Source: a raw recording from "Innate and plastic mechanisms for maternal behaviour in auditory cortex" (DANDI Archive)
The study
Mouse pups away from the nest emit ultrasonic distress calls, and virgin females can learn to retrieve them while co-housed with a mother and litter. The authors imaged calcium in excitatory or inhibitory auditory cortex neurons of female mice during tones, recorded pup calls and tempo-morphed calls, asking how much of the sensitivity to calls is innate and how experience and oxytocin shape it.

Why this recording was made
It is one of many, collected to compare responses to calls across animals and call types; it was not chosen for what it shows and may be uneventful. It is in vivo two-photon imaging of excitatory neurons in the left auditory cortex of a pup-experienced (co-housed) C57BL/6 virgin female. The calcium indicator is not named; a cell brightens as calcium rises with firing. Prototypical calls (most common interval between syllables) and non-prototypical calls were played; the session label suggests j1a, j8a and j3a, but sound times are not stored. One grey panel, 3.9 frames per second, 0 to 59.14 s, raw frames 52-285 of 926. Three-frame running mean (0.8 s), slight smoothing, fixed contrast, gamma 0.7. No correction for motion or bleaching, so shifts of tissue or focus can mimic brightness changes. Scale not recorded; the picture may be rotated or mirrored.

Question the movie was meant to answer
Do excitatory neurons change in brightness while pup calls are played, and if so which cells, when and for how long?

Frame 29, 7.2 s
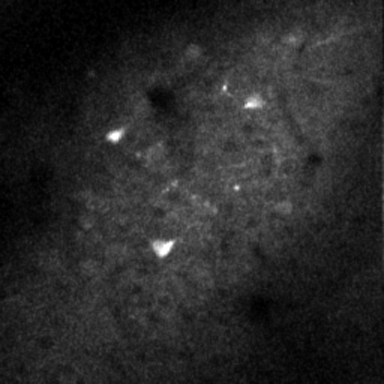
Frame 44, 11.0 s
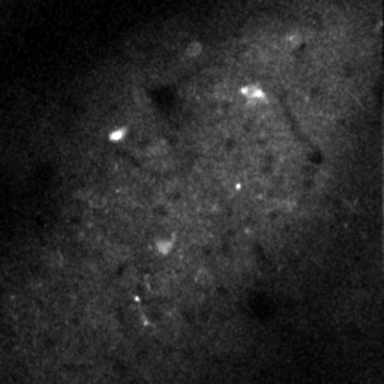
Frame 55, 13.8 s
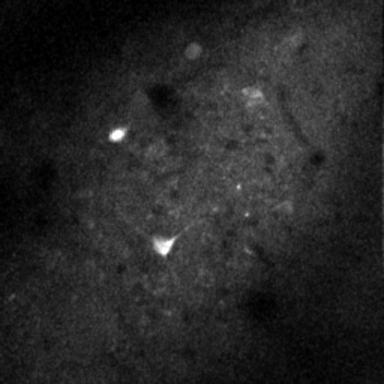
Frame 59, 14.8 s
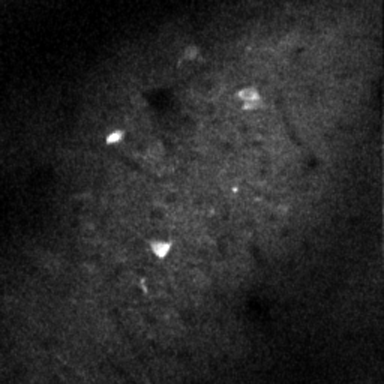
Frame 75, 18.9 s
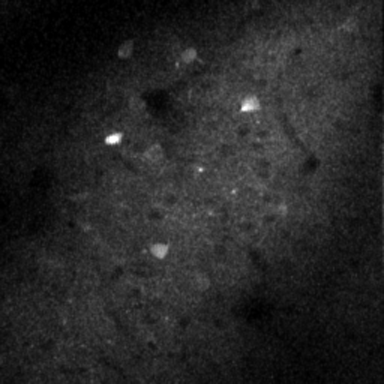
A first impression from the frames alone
Scattered fine fragments recur as a fixed constellation, probably one arbor crossing the slice. Seen: the recurring bead and process do not light alone. Near 3.3, 35.3-36.1 and 50.7 s a row of puncta above the angular soma and a separate lower point are visible with them. Near 8.4 s the lower point and a satellite beside the bead are visible, and the satellite returns at 33.8-36.1 s. In the sheets the offsets from the bead look almost the same each time. The notes treat most of these as transient fibres or exposure by movement. Inference: the fragments belong to one dendritic or axonal arbor, or to a few co-firing fibres, so this group may act as one hidden cell. A repeated return to one depth could also expose the same set, but bead brightness varies several-fold among frames with similar background.

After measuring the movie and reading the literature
Scattered brain fibre fragments light up together
In the hearing cortex of one mouse, eleven separate specks and short fibre pieces brightened together with a central bead and its process in five events of one recording and one of another, probably because they are parts of one neuron, although no tracing proves it.

What could not be tested comes first. There is no z-stack, so continuity between the pieces is inferred; sound times are missing, so a shared response to calls is not excluded; and only excerpts were available.

The claim was that a bright bead, its process, a beaded row, a lower point and a satellite light together and form one arbor. Four of these five listed parts hold up in the main movie. Bead, row and lower point correlate with the process at 0.70, 0.88 and 0.86, with little change after motion regression or in low-motion frames. The satellite does not hold: it is dark in three of five main events, although it does correlate in the second recording.

Seeding on the process revealed 11 further fragment masks, including parts of the row and the lower point, up to 262 of 384 pixels apart. In five events, 11, 9, 9, 10 and 10 of 11 rose above two quiet standard deviations, and no single event carries the result. Outside events they are uncorrelated, as expected of noise.

In rec_15980555, a separate recording of this field, all 11 correlate at 0.30-0.81. This is one event, however, and five cell-body regions rose in it too, so it repeats the observation without separating one neuron from co-firing neurons. A third recording had no clear process event. Another animal showed no such group at the same coordinates.

Depth exposure alone is unlikely: background pattern barely changed in event frames, and intermingled dots stayed dark. A harsh control removing regional pattern cut the bead to 0.22, though the row stayed at 0.75; it may also remove real activity. Averaging and smoothing cannot pick out distant pieces, but hide lags below 0.8 s, and display clipping makes the bead's size and decay unreliable.

My reading, about 75%, is one neuron's arbor, probably dendrite. Co-firing fibres or cells take about 20% and depth about 5%. The parent soma is unresolved: no soma centre follows the group in both movies, yet the edge of the lower touching cell correlates at 0.38 and 0.44 while staying flat in two of five main events.

The record does not mention such fragments; the paper was unavailable. The nearest opened paper, PMC11677229, groups two-photon pixels into tufts by correlation; PMC6974354 shows branches of one tuft sharing events; PMC12121936 treats far-apart pieces of one neuron as a known analysis problem. What remains new is only this instance: one set of fragments, in one mouse, with six events. Its use is a caution that separate active spots here need not be separate cells.

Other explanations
1) Several neurons or fibres co-firing, possibly to a call (about 20%). For: sound times absent; five cell-body regions rise in the 555 event; spot (170,313) correlates 0.46 in main. Against: in main the same 9-11 of 11 pieces return in five events with no soma centre following them, and nearby dots do not join. Sound-locking and z-tracing would decide; neither can be run.

2) Repeated return to one depth (about 5%). For: the tissue moves and the piece sets vary slightly. Against: motion regression and low-motion results; background similarity 0.847 +/- 0.029 in event frames and 0.857 +/- 0.023 in quiet frames; events at displacements from near 0 to about 5 px. Counter-evidence: removing 8 components of the regional pattern lowers the bead to 0.22, row to 0.75, lower point to 0.71, other fragments to 0.44-0.61; these components explain 0.67 of the group signal and may contain it. True depth was not measured.

3) One axon: part of the 75%. Beaded row favours it; the thick bead joined to a process favours dendrite. Undecided.

4) Arbor of the lower touching cell: also part of the 75%; edge correlation for, two flat events against.

5) Processing artefact. Three-frame averaging, 0.6 px smoothing and enlargement act locally in space or equally on all pixels in time, so they cannot choose distant pieces; averaging can hide lags under 0.8 s. Background subtraction makes negative halos only nearby. Clipping distorts the bead. Excerpting (234 of 926 and 234 of 1220 raw frames) limits the event count and could exaggerate consistency.

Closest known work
Nearest: PMC11677229 (opened). CaImAn groups pixels by temporal correlation into apical tufts over 100 um across from two-photon movies in barrel cortex. Same: pieces of one tuft sharing events. Differs: scale and tuft identity are known there, and volume imaging supports it.

PMC6974354 (opened): layer 5 tuft signals in V1 correlate across sibling branches (mean r 0.92); small proximal events can fail distally. Differs: sparse, identified cells.

PMC12121936 (opened): pieces of one axon or dendrite can be disconnected, far-apart ROIs; grouped by correlation, checked across two environments, as here across two recordings.

PMC9233502 (not opened; abstract): tuft and basal dendrites of auditory cortex L2/3 neurons after fear conditioning.

What is left as new: only this instance, in this dataset.

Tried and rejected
Rejected: the satellite as a dependable member, and dots (149,216) and (247,214) as members; the angular neuron as parent (process correlation -0.13 and 0.03), while its own dendrites follow its soma at 0.44-0.56 in three movies, a positive control. Depth exposure judged unlikely, not excluded. Earlier wording that no visible soma follows the group is narrowed: the lower touching cell's edge remains a candidate. The count of 0 of 85 other maxima above 0.55 in main is circular, because fragments had been removed from that list, and is not used. First registration script failed. Not testable: sound response, tracing, rec_15980557.

